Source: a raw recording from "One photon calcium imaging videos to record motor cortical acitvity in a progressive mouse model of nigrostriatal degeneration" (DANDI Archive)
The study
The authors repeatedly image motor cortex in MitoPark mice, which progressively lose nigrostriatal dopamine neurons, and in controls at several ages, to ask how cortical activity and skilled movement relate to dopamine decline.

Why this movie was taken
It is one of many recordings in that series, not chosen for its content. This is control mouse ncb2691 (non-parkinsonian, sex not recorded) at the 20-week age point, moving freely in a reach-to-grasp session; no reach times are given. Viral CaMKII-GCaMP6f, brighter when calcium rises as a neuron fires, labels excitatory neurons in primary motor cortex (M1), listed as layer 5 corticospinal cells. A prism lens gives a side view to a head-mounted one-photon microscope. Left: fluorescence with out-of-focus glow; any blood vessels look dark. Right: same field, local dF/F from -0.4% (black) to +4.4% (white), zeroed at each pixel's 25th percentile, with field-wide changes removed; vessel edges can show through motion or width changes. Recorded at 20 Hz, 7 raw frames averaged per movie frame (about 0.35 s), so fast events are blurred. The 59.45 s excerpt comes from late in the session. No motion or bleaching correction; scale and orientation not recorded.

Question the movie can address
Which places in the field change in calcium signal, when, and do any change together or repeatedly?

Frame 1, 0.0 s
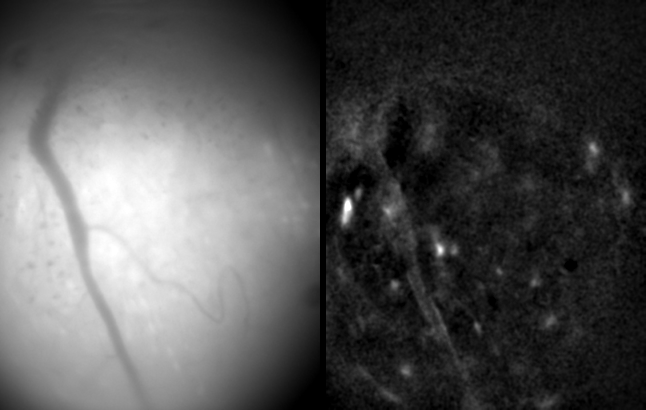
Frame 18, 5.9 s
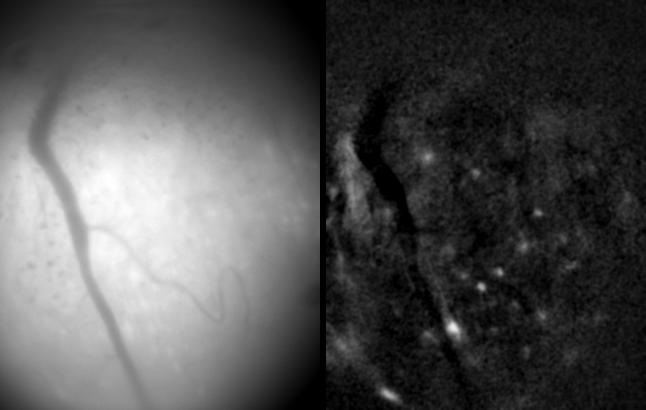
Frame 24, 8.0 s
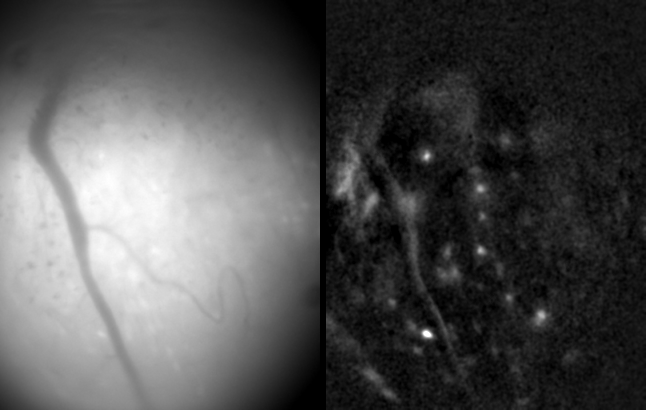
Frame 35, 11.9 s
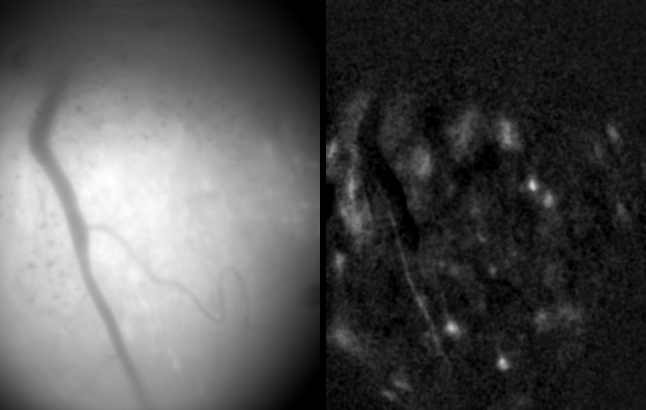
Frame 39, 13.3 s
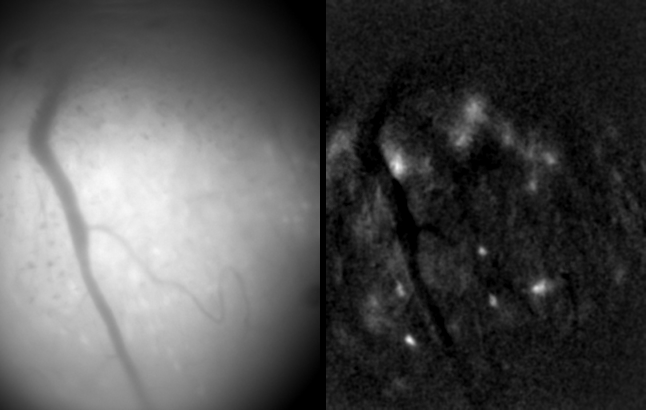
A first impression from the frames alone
The most recurrent neuron begins the movie as a dark, cell-sized spot below its usual baseline. Seen: a small dark spot lies at one fixed place at 0.0, 1.4, 3.1 and 4.9 s and is not evident in later sampled frames. Its position matches the far-loop cell that later fires repeatedly. Since dF/F is zeroed at each pixel's 25th percentile, black means the site was dimmer than for most of the minute. Inference: the cell may have been unusually quiet at first, with resting calcium or tonic firing rising afterwards. Its apparent quiet between later bursts may then include low-rate firing. Bleaching would normally make early frames brighter, so it does not easily explain an early deficit. The notes describe only the cell's bright events.

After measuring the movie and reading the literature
Busy neuron looks dark when it goes silent
One very active motor-cortex neuron shows as a black spot for its first 5.5 seconds because it is quiet then, while the display takes its zero from a minute in which it is mostly active; the same black spot returns at about 43-46 seconds.

What could not be tested comes first. There is no electrical recording, no behaviour timing and no footage before the excerpt, so 'silent' means at the lowest calcium level seen, and its cause is unknown.

The dark spot is real and belongs to one neuron. In all 16 first frames a sharp black disc sits on the cell that later bursts, and it is gone at frame 17. Rebuilt from the fluorescence panel, it lies 0.96% below zero while its surroundings do not. Only 1 of 109 inactive sites dips below the black limit, and only just. Motion and saturation are excluded.

The first reader missed its return: the disc is black again in frames 123-133 and briefly at three earlier moments. A lasting rise in resting calcium after 5 s is therefore not needed. The late floor is 0.07 to 0.30% above the early one depending on the frames compared, within the spread of inactive sites (6-29% of them change as much), and the early period itself drifts by 0.24%. A shift smaller than about 0.3-0.4% would escape us.

Could the processing produce the look? Yes. The display zeroes each pixel at its 25th percentile within this excerpt. This is the most active of 85 cells, so its zero falls 0.96% above its floor. Re-zeroing at the 5th percentile removes the deficit. A synthetic cell with equal floors and this activity went dark in 20 of 20 implants, and in 0 of 20 with most activity removed. That shows sufficiency, not cause. A different excerpt would set a different zero; seven-frame averaging cannot make a 16-frame deficit, but it hides brief events.

Elsewhere, dark-going cells occur in 4 of 5 other movies (1/71, 6/64, 0/42, 3/40, 5/55), and floor depth follows a floor-independent activity count in 4 of 5. The exception, rec_16238394, shows no relation, and 3 of its 51 little-active cells are dark, so activity is not the only cause of dark sites. My earlier correlation was partly circular and is withdrawn.

The first reader was right that the cell was quiet at first and that its later gaps are seldom full rest: after frame 16 it is over 0.5% above floor in 91% of frames. Low-rate firing and slow calcium tails explain this equally well.

The nearest paper opened, PMC7815594, already states that ongoing firing raises baseline fluorescence so that silence reads as negative. Only this instance is left. The source preprint, in the parts read, does not report it.

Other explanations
1. Lasting rise of resting calcium or tonic firing after 5 s, about 5%. For: the late floor is +0.07 to +0.30% higher depending on the window. Against: within the spread of inactive sites; the tail from frame 110 with a 2 s decay predicts +0.22% for frames 126-133 anyway.
2. Low-rate firing between bursts, during the active epochs only, about 50%, compatible with the best explanation. For: over 0.5% above floor in 91% of frames after 16; fitted decays range from 0.64 to 3.2 s, and with a 0.9 s decay the falling phases need extra input (+0.39 a frame). Against: with a 2.0 s decay they need none (-0.04). Undecided.
3. Active inhibition below a tonic rate at 0-5.5 s, about 5%. Layer 5B cells can be suppressed (PMC4451462), but silence and inhibition look the same here; no behaviour times.
4. Debris, motion or registration offset, below 1%.
5. Halo of the 25 px background subtraction, about 1%: the spot is solid when neighbours are quiet.

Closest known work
Nearest: PMC7815594 (opened; zebrafish data and simulations): ongoing firing lifts baseline fluorescence, so silencing reads as negative. Same principle; here the tissue is mouse M1 and the zero is a display percentile. Nothing of principle is left as new, only this instance. PMC8032960 (opened): choice of F0 changes conclusions; no dark cell. PMC4451462 (opened): layer 5B M1 cells at 0-15.9 Hz, enhanced or suppressed by movement; patch recording, not imaging. PMC13252005 (opened): same data set, group-level rates in the parts read.

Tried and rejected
Motion, saturation and bleaching, ring deficit, and a lasting step in the floor (not detected, sensitivity about 0.3-0.4%). Matching the cell to the 16-week movie (about 16 px shift, high error; no identity claimed). The first correlation of floor depth with active fraction (rho 0.32-0.79) used the floor in both measures; replaced by the rise count (rho 0.15-0.64). The first 3 implants were too weak (-0.59 to -0.72%); replaced by 20 at the target's amplitude.

